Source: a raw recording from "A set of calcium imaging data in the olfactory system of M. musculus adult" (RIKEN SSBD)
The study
In vivo two-photon GCaMP imaging at several stages of the adult mouse olfactory system, comparing activity during nasal airflow (natural breathing, artificial sniffing or continuous flow) and during odors at several dilutions.

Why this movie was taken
It is one of a series with amyl acetate/valeraldehyde mixtures under continuous or periodic airflow. Here the mixture is 'AAval' 1:100000 (from the file label; proportions unknown) with continuous airflow instead of sniff pulses (from label 'Con'); the odor itself may be pulsed. The target is olfactory bulb mitral/tufted cells, inferred to be dendrites in glomeruli. GCaMP variant and mouse line are not given. Both panels show the same 509 x 24 µm strip, 0.66 µm per displayed pixel (enlarged 3x). Top: fluorescence, gray, fixed contrast, lightly smoothed. Bottom: dF/F against the mean of 41-46 s, 4 µm blur: black no change, red +30%, yellow +80%, white +150% or more, blue -25%, cyan -50%. 188 frames, 0.106 s apart, each the mean of 3 scans, cover 41.0-60.8 s of a 315 s recording. Odor times are not recorded; the first of six presentations is inferred at about 48 s. No motion or bleaching correction; detector offset not subtracted.

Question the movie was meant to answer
Does fluorescence along the strip change around the odor presentation under continuous airflow, and if so where, when and in which direction?

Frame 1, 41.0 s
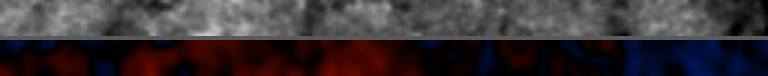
The strip probably crosses a row of glomeruli in the olfactory bulb, where mitral and tufted cells spread their apical dendrites to receive input. In the mouse, sensory neurons expressing the same odorant receptor send axons to the same few glomeruli and release glutamate onto these tufts. The tufts depolarise, calcium enters and GCaMP brightens, while periglomerular and granule cells inhibit the mitral and tufted cells and can push their activity below rest. Sniffing normally delivers odor in pulses, and in other work many sensory neurons also respond to the airflow itself. Steady flow removes that rhythm, so the experiment asks what a dilute amyl acetate/valeraldehyde mixture does to the dendrites, by excitation or suppression, without sniff-locked input.

The odor is not expected for about 7 s, so the dendrites should be at their resting activity in flowing air. GCaMP fills broad mottled patches, as expected of dense tufts, separated by dim gaps that are probably glomerular borders or vessels. Calcium is not uniform: several neighbouring patches sit modestly above their own baseline mean, while those at one end sit slightly below it. This probably reflects spontaneous or airflow-driven activity differing between glomeruli, though a small tissue shift or noise could contribute in a single frame.

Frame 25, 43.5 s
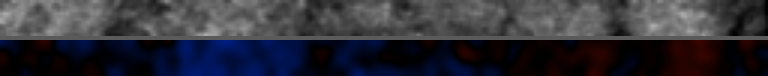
The resting dendrites are not quiet: calcium rises and falls glomerulus by glomerulus well before the expected odor. The broad patch near one end of the strip swings most, falling about 13% below its mean at 41.4 s, rising about 10% above it by 41.8 s and bursting again to about 15% above at 42.8 s, with dips of 5-8% between and after. The patch at the opposite end follows its own course, rising about 11% at 41.6 s and 7% at 42.7 s, when the first is slightly low. The largest swings fill one patch and stop near its dim border, which fits shared activity within a glomerulus better than noise or whole-field movement, though local movement in depth remains possible.

In other work, external tufted cells burst spontaneously, and gap junctions and glutamate spillover synchronise tufts sharing a glomerulus; something similar probably acts here. The dips need not be active inhibition, since the baseline mean includes the bursts. Any odor response must outlast or exceed these fluctuations.

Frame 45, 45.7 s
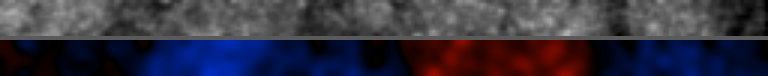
Neighbouring glomeruli are now in opposite states, still about 2 s before the expected odor. The tufts of the strongly fluctuating glomerulus were active on and off from 43.9 s, reaching 8-10% above their mean at 44.6 and 45.3 s, then fell to about 12% below by 45.7 s. Over the last 0.2 s, a stretch of dendrites beyond the next patch rose from rest to about 10% above its mean, with sharp limits. It spans about 120 µm and a faint internal border; the two halves rise together, so it is probably one large glomerulus, or two that are active together.

Short-axon and periglomerular cells can carry inhibition between glomeruli, so one tuft might be suppressing another, but a single coincidence could equally be independent bursting. A bright crescent in the first tuft, probably a dendrite bundle, faded with the fall. Losing that much signal so quickly demands a fast GCaMP, so a slight focal shift may contribute, although the borders stayed in place.

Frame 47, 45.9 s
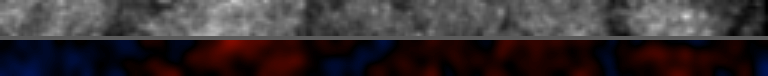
The strongly fluctuating glomerulus recovers again, its tufts climbing from about 10% below their mean at 45.8 s to about 5% above it at 45.9 s. Renewed firing shared by its mitral and tufted cells would produce such an abrupt turn, with calcium entering dendrites across the tuft almost together. The rise stops sharply at the dim border on one side and grades off on the other, where part of the patch lags.

Meanwhile the large glomerulus was already fading at 45.8 s, before its neighbour recovered, and is almost back at rest. That order would allow release from inhibition, but the glomerulus beyond it has also edged up by about 4%. These other changes are no larger than ordinary scatter, so neither mutual silencing nor common drive is shown, and loosely independent bursting remains the simplest reading. With odor still about 2 s away, this is probably baseline activity.

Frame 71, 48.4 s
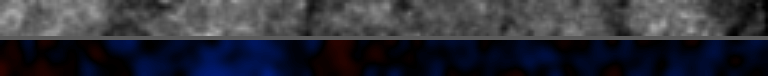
The glomeruli keep bursting on their own timing, and nothing yet stands out as an odor response, although the current frame falls just after the inferred onset. The strongly fluctuating tuft fell to about 8% below its mean by 46.3 s, with the large glomerulus also dipping, then fired its strongest and longest burst so far from 47.0 to 47.5 s, peaking about 16% above. Its immediate neighbour peaked slightly earlier, at about 13% at 47.0 s, which fits shared excitation or airflow drive better than mutual silencing. As that burst ended, the tuft beyond the large glomerulus rose to about 12% at 47.7 s, so activity peaked at different times in different tufts.

By 48.4 s the fluctuating tuft is about 6% below its mean, and the large glomerulus has been 2-6% low since 47.9 s. That could be the start of odor-evoked inhibition through periglomerular cells, but the dips are no deeper than the ones at 46.3 s, and odor may not yet have reached and activated the receptors. Only a dip that persists would support suppression. At 48.0 s the dendrite-like crescent stayed slightly brighter than the tuft around it, which suggests calcium lingering in particular dendrites or a small focal shift.

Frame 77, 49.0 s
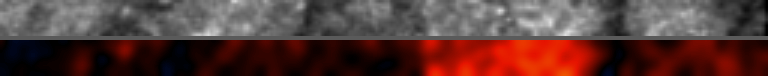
The large glomerulus has just fired its strongest burst so far, the first plausible odor response, about 1 s after the inferred onset. Its tufts sat near rest until 48.8 s, edged up at 48.9 s, then jumped to about 23% above their mean in one half and 32% in the other by 49.0 s. Such a step, filling both sides of the faint internal border but stopping sharply at the outer ones, suggests dendrites sharing strong synaptic input, perhaps from sensory neurons whose receptors bind the mixture. Fine bright dendritic processes appear within it. It is already two to three times the roughly 10% burst at 45.7 s, so it exceeds anything this tuft did before odor; persistence would confirm a response.

The fluctuating tuft dipped about 10% below its mean at 48.5 s but was back near rest by 48.7 s, so this was not sustained suppression. The patch between the two tufts had its own burst of 9-12% at 48.6-48.8 s, fading as the large one began. The glomerulus across the gap turned from 7% low to 8% high at 49.0 s, which could be common drive or its own response beginning.

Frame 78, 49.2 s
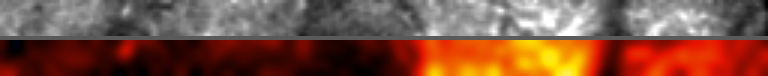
The large glomerulus has kept climbing and now probably shows a real odor response. In about 0.1 s its dendrites went from 23-32% to about 50% above their mean in one half and 67% in the other, some five to seven times its largest burst before the expected odor. Sensory neurons carrying a receptor that binds the mixture would produce this by releasing glutamate across the tuft, with external tufted cells and shared glutamate probably amplifying it. Calcium is uneven inside the tuft, highest in the half with the brightest dendritic processes, so its dendrites may receive different drive or differ in excitability.

The glomerulus across the dim gap has now joined, rising from about 8% to 31%, with its own dendrite bundles brightening. Its smaller rise could reflect lower receptor affinity. The fluctuating tuft and the patch at the far end each rise by 8-9%, while the patch immediately beside the large glomerulus gains only about 4%. Scattered light from the large glomerulus would brighten its nearest neighbour most, so the distant rises are more likely weak common drive. No suppression is evident, and, if the flow really is continuous, strong activation does not need sniff pulses.

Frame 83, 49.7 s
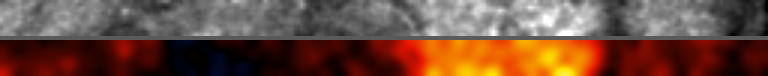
The large glomerulus holds its activation, which strengthens the case for an odor response. Its dendrites peaked at about 75-85% above their mean at 49.3-49.4 s, relaxed to about 50% by 49.6 s, then edged up to 55-60%. A strong onset settling to a raised level suggests continuing sensory input, with the early peak probably trimmed by periglomerular inhibition, presynaptic depression or the end of a tufted-cell burst. A fringe of fine processes along its border with the next patch also stays 20-30% raised, perhaps dendrites of the same glomerulus.

Other glomeruli respond too, more weakly. The one across the gap peaked at nearly 40% at 49.3 s and then held 11-15%, and the patch at the far end has stayed 9-14% above its mean since 49.2 s, a level it had touched only momentarily before odor. Weaker sensory input, or drive shared across the bulb, could sustain them. The fluctuating tuft behaves differently: it rose about 20% at 49.3 s, then was back at rest or about 3% below by 49.6 s. That is shallower than its pre-odor dips, so it is not evidence of odor-evoked suppression.

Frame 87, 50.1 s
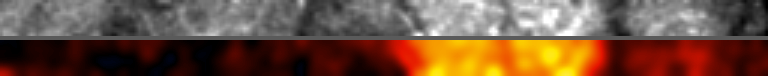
The large glomerulus stays strongly activated, and its calcium waxes and wanes on top of that plateau: its dendrites climbed from 55-60% to about 87-98% above their mean at 49.9 s, then eased to about 66%. This second peak came about 0.6 s after the first and was slightly larger, so sensory input probably persists while the tuft is driven again, rather than settling after one adapting peak.

The glomerulus across the gap rose again with it, to about 28%, and the far end patch held 10-13% until 50.0 s. The fluctuating tuft rose from rest to 16-18% at 49.9-50.0 s, then fell back within one frame. These tufts also peaked together at 49.3 s, unlike their mostly independent activity before odor, so something common is pacing them. The 0.6 s interval matches the artificial sniff used in companion recordings of this strip with periodic airflow, so leftover pulsing of air or odor, or residual breathing, is plausible; centrifugal input or tufted-cell networks are alternatives. Tissue movement could contribute, although the intervening patch stayed about 4-8% up throughout. No sustained suppression appears.

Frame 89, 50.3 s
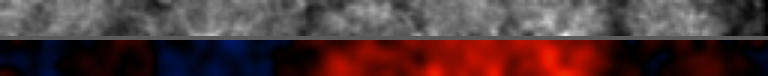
The large glomerulus is losing its calcium signal quickly, having dropped below its earlier plateau. Its dendrites fell from about 66% above their mean at 50.1 s to 43% at 50.2 s and 21% at 50.3 s, with both halves declining together. Sensory drive may be weakening as the odor ends or the receptors adapt, or periglomerular inhibition may be cutting off the latest tufted-cell burst. This trough is deeper than the 50% at 49.6 s, but only a failure to rebound would mark the end of the response.

The glomerulus across the gap and the far end patch have returned to rest at the same time, which fits loss of a shared drive, and the fluctuating tuft sits only about 3% below its mean. The intervening patch instead rose from about 8% to 15%, its strongest activity so far. It also burst just before the large glomerulus did, so its excitation may be restrained while its neighbour is strongly active, or may simply follow another phase. Its opposite course also argues against a uniform focal shift, though local movement remains possible.

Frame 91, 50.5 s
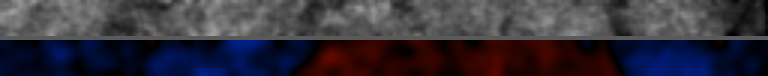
The large glomerulus has lost most of its calcium signal, so the drive to its tuft has probably dropped sharply. Its dendrites fell from about 21% above their mean to 10% at 50.4 s and 5% at 50.5 s. Since 50.1 s the signal has roughly halved every 0.1 s, as expected when calcium entry has stopped and pumps and GCaMP unbinding set the pace. The bright processes within it faded too. This could be odor offset, or a deep trough before another burst.

The intervening patch also fell, to about 7%, ending its opposite course. The glomerulus across the gap went from rest to about 8% below its mean, the fluctuating tuft to about 6% below, and the far end patch to 4% below. These flanking dips could reflect inhibition spread by short-axon and periglomerular cells, but the first two tufts fell as far before odor, and nearly every region fell in the last 0.1 s, so withdrawal of common drive or a slight focal shift is equally plausible. Only dips that persist would indicate odor-evoked suppression.

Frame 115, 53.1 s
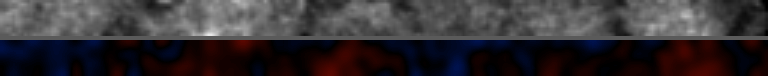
The large glomerulus has returned to its resting state, so its strong activation lasted about 1.4 s, from 49.0 s to just before 50.5 s. Its dendrites stayed within about 7% of their mean afterwards, with only a weak rise at 51.7 s. This lack of rebound favours real loss of sensory drive over a trough between bursts, probably because a brief odor pulse ended; receptor adaptation could contribute.

The flanking dips were shallow and brief. The glomerulus across the gap stayed 3-8% low until 51.2 s, then rose to 7% above. The far end patch, which had been raised during the response, was 3-7% low to about 51.0 s and again at 51.3-51.4 s, slightly beyond its pre-odor range, so a short inhibitory aftermath is possible but small. The fluctuating tuft swung from 6% below to 8% above its mean by 51.0 s, dipped about 13% at 52.5 s and was 7% up again at 53.0 s, as it had before odor. By 53.1 s the tufts show weak, mixed activity, probably their spontaneous or airflow-driven background.

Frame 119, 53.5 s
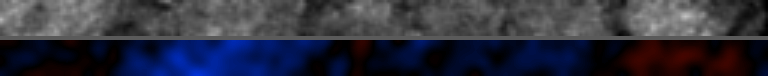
The strongly fluctuating glomerulus is sinking into another trough about 3 s after the large glomerulus lost its odor response. Its dendrites slid from slightly above their mean at 53.1 s, through roughly 9% below at 53.3 s, to about 12% below by 53.5 s, and the crescent of dendrites faded with them. A progressive fall across the tuft fits a pause in its mitral and tufted-cell bursting, with calcium being cleared. The depth matches its pre-odor dips, so this is probably its ongoing activity; delayed inhibition by periglomerular or granule cells would need a longer dip to be credible.

The intervening patch stayed about 4-5% above its mean until 53.4 s, then faded, while the glomerulus across the gap dipped about 3% below rest and recovered to about 5% above. These differing courses argue against a uniform focal shift and again suggest independent timing. The large glomerulus sits only slightly below rest, with no renewed activation.

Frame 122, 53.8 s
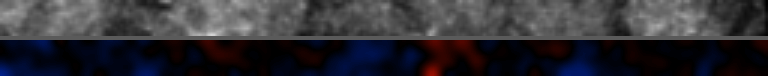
The strongly fluctuating glomerulus has fired another brief burst, so its trough was only a pause. Its dendrites recovered from about 12% below their mean at 53.5 s to just below it at 53.6 s, reached about 7% above by 53.7 s, and were back near rest by 53.8 s. A dip this short makes delayed inhibition unlikely and fits resumed tufted-cell bursting, shaped by ongoing airflow or network drive. The crescent of dendrites brightened with the tuft, but it lies at the strip's edge, so slight tissue movement may exaggerate its change.

The glomerulus across the gap moved the opposite way, from about 5% above its mean to 5% below at 53.7 s, again favouring independent timing over uniform movement. In the large glomerulus, only dendrites near its border with the intervening patch rose, locally to about 10% for two frames. This is probably local spontaneous input, since the rest of the tuft stayed near rest and shows no renewed odor response.

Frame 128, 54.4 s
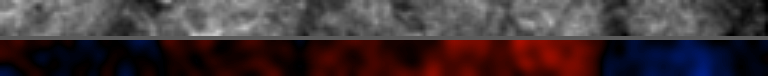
The large glomerulus is becoming active again, about 4 s after its odor response ended. Its dendrites sat 2-3% below their mean until 54.1 s, then rose to about 4% above at 54.2 s and 10-14% by 54.4 s, highest in the half beside the gap. The local rise at 53.8 s had gone within a frame, so it did not seed this one. At this size, slightly above the 45.7 s burst, it is probably renewed spontaneous or airflow-driven tufted-cell firing; only further growth would suggest late odor drive.

No neighbour clearly fired first: the fluctuating tuft and its crescent moved up only about 4% at 54.0-54.1 s and fell back, and the glomerulus across the gap gained about 3%, both within ordinary scatter. That second glomerulus then slipped to about 6% below its mean as the large one climbed. They rose together during odor, so this opposition suggests independent timing or brief lateral inhibition. The sharp reversal at the gap argues against uniform focal movement.

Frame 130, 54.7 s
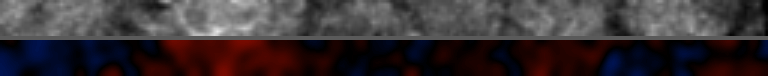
The large glomerulus is losing its renewed activity, so this was probably another short spontaneous or airflow-driven burst rather than late odor drive. Its dendrites eased from 10-14% above their mean at 54.4 s to about 10% at 54.6 s and 2-4% by 54.7 s, never approaching the 50-98% reached after the inferred odor onset.

As it faded, the fluctuating tuft fired, its dendrites climbing from about 4% at 54.4 s to 12% at 54.6 s, with the crescent brightening, then easing slightly. Recurrent tufted-cell bursting would explain this, but its bursts have come at uneven intervals, so no breathing-like pacing is evident.

The glomerulus across the gap stayed about 6% low at 54.6 s, then recovered almost to rest as the large one quietened. Release from brief lateral inhibition could explain that, but so could independent timing. The dip's quick end again argues against sustained suppression.

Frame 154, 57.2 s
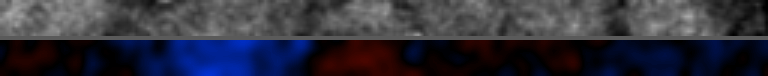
The strongly fluctuating glomerulus keeps alternating between burst and pause and is now in its deepest and longest trough so far, while the large glomerulus stays near rest. The fluctuating tuft was about 10% below its mean at 55.0 s and again at 55.6 s, rose to about 8% above by 55.9 s and 5% at 56.4-56.5 s, then slid from 56.7 s to about 15% below at 57.1 s and is still about 12% below. Its pre-odor dips reached 13% but lasted no more than about 0.4 s. Tufted-cell firing has probably paused for longer while calcium clears; seven seconds after the response, delayed odor inhibition isn't needed to explain it.

At 56.4 s the crescent and rim dendrites were slightly brighter than the core, as at 48.0 s. A subset of dendrites may fire longer or clear calcium more slowly, although a focal shift could mimic it.

The intervening patch is about 6% above its mean, sharply opposed at the border. Lateral inhibition or independent timing could explain that, but bleaching could not. The large glomerulus's lack of renewed strong activation supports a single, brief odor response.

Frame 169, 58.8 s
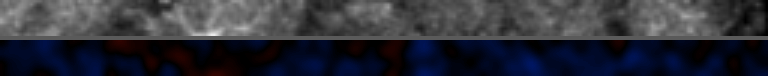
The strongly fluctuating glomerulus spends most of this interval below its usual level, recovering only to about rest. Its dendrites came up to their mean at 57.5 s, were about 12% low at 57.7 s, near rest at 57.9 s, 15% low at 58.3 s and still 14% low at 58.5 s, then near rest by 58.7-58.8 s. Until that recovery they averaged about 9% below their mean, a depression longer than any before odor. The other patches stayed close to rest, so bleaching or a general loss of signal does not explain it; fewer tufted-cell bursts, or a slow local focal shift, could. Coming 7-8 s after the response, it cannot be tied to the odor from one presentation.

The intervening patch stayed roughly 5-12% above its mean at 57.7-58.3 s, whether its neighbour was low or recovered. That weakens strict reciprocal inhibition across their border.

At 58.7 s the crescent was about 6% up while the core had only returned to rest. Slow calcium clearance cannot explain a lead during recovery; earlier firing by those dendrites could, as could focal movement, since fine structure appears and vanishes with each swing. The large glomerulus remains near rest, with no second odor response.

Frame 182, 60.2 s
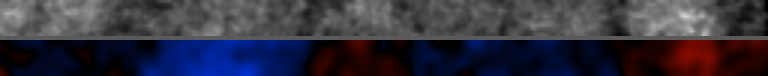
The glomeruli are still trading small bursts about 10 s after the large one's odor response ended. The fluctuating tuft reached 6-8% above its mean at 59.0 s with its crescent of dendrites bright, was about 10% low by 59.4 s, only just regained its mean by 60.0 s, and is now 12-14% low again. Its bursts stay below the 16% reached before odor, so its activity remains weaker than at the start.

The glomerulus across the gap reached about 9% above its mean at 60.1 s and is still 7% up, similar to its other small peaks since the odor, with its bright dendritic processes prominent. It tended to rise as the large glomerulus fell: the large one was about 5% up at 59.8 s while this one was 5% low, and the order is now reversed. Lateral inhibition by short-axon and periglomerular cells could produce this alternation, but the differences are near the scatter and the two rose together during odor, so independent timing is equally plausible. The large glomerulus shows no second sustained activation.

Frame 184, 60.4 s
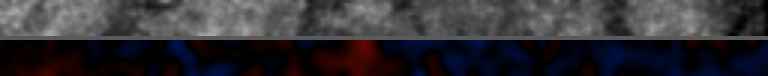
The small burst in the glomerulus across the gap has ended, and the fluctuating tuft is coming out of its trough. The former's dendrites dropped from about 7% above their mean to rest by 60.3 s and about 2% below at 60.4 s, their bright processes fading too. Firing in that tuft has probably paused, with calcium being cleared; so small a change is near the ordinary scatter, and slight focal movement could contribute.

The fluctuating tuft recovered over two frames, from 12% low to about 8% low and then to rest, a pause of only a few tenths of a second. The intervening patch stayed about 5% above its mean both while its neighbour was low and as it recovered, which again argues against strict reciprocal inhibition.

The large glomerulus stayed 1-4% below rest although its neighbour fell silent. That does not fit simple alternation between the two, and favours independent timing of ongoing activity, with no renewed odor response.

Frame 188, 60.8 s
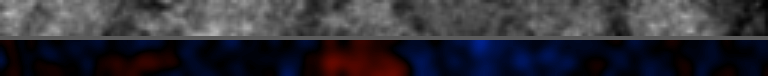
The strongly fluctuating glomerulus completes one more burst as the recording segment ends. Its dendrites climbed from rest at 60.4 s to about 4% above their mean at 60.5 s and 10% at 60.6 s, the bright crescent of dendrites strengthening with them, then fell to about 2% below by 60.8 s. A short volley of tufted-cell firing would explain this.

The intervening patch dipped to rest at 60.5 s, then rose to 6% and 9% by 60.7 s and held about 7% as its neighbour quietened. It overlapped and outlasted that burst, which suggests offset timing rather than strict mutual inhibition. The large and end patches slipped slightly while both rose, which argues against uniform focal movement.

The large glomerulus has settled about 4-5% below its mean, too slight to separate suppression from background variation. Its strong, roughly 1.4 s activation remains the dominant response to this presentation, accompanied by weaker rises across the gap and in the far end patch: excitation concentrated in one glomerulus under continuous airflow, with onset timing still inferred and no clear sustained suppression.

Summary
Sensory neurons that share a receptor converge on the same glomeruli, where they excite mitral and tufted-cell dendrites; GCaMP reports the resulting calcium entry, and local interneurons can restrain it. The strip probably crosses several such tufts. Before odor (41-48 s) they were already active: one tuft swung from about 13% below its mean to 16% above, often within a few tenths of a second, while the others mostly kept their own timing.

At 49.0 s, about 1 s after the inferred onset, a large glomerulus about 120 µm across brightened abruptly. It averaged 75-85% above its mean at 49.3-49.4 s, peaked again at 87-98% at 49.9 s, and was nearly at rest by 50.5 s. This fits sustained sensory drive with a second surge on top of it. The glomerulus across the dim gap stayed 11-39% up throughout 49.2-50.1 s, and the patch at the far end 9-14% up until 50.0 s. From 51 s to 60.8 s the tufts returned to small bursts and pauses, and the large one never exceeded about 14%.

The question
Yes, fluorescence changed around the inferred presentation, and the clear direction is upward. It rose most in one large glomerulus from 49.0 to about 50.4 s, reaching about nine times its largest pre-odor burst (10%) and stopping at sharp borders. Weaker rises, with peaks of 39% and 28%, occurred across the gap, and smaller ones at the far end. The patch right beside the large glomerulus rose least, so scattered light is an unlikely cause. If the flow was truly continuous, excitation does not require sniff pulses; in a companion recording of the same mixture with periodic airflow, the same glomerulus started at about the same time and peaked higher, at about 135%.

Suppression is not established. The flanking tufts dipped only 4-8% at 50.5 s and were mostly back by about 51.3 s; two of them had fallen as far before odor. The fluctuating tuft averaged about 9% low at 56.8-58.6 s, too late to assign to the odor. Inferred odor timing, a single presentation and possible movement in depth limit the conclusion; lateral drift was negligible. The other five presentations would test it.

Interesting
1. Under continuous airflow the resting tufts showed no regular rhythm and little synchrony, whereas in the periodic-airflow recordings all tufts were locked to the 0.6 s sniff. This fits airflow itself pacing the bulb; in rats, continuous nasal flow likewise produced no slow bulbar rhythm [PMC3027679]. Confidence is fairly high for this pair of conditions. Recording respiration and intranasal pressure together would secure it.

2. The odor response nevertheless had two peaks about 0.6 s apart, shared by the large glomerulus, its neighbour across the gap and the fluctuating tuft. Residual pulsing of air or odor, breathing, or network drive during sustained input could cause this. Confidence is moderate, from one trial. Aligning all six presentations to valve and breathing signals would test it.

3. A crescent of dendrites was sometimes slightly brighter than the rest of its tuft (48.0, 56.4 and 58.7 s). It might belong to cells with their own firing pattern. Confidence is low: it otherwise follows the tuft closely, the differences are a few percent, and a focal shift at the strip's edge could mimic them. Sparse labelling with volumetric imaging could resolve it.

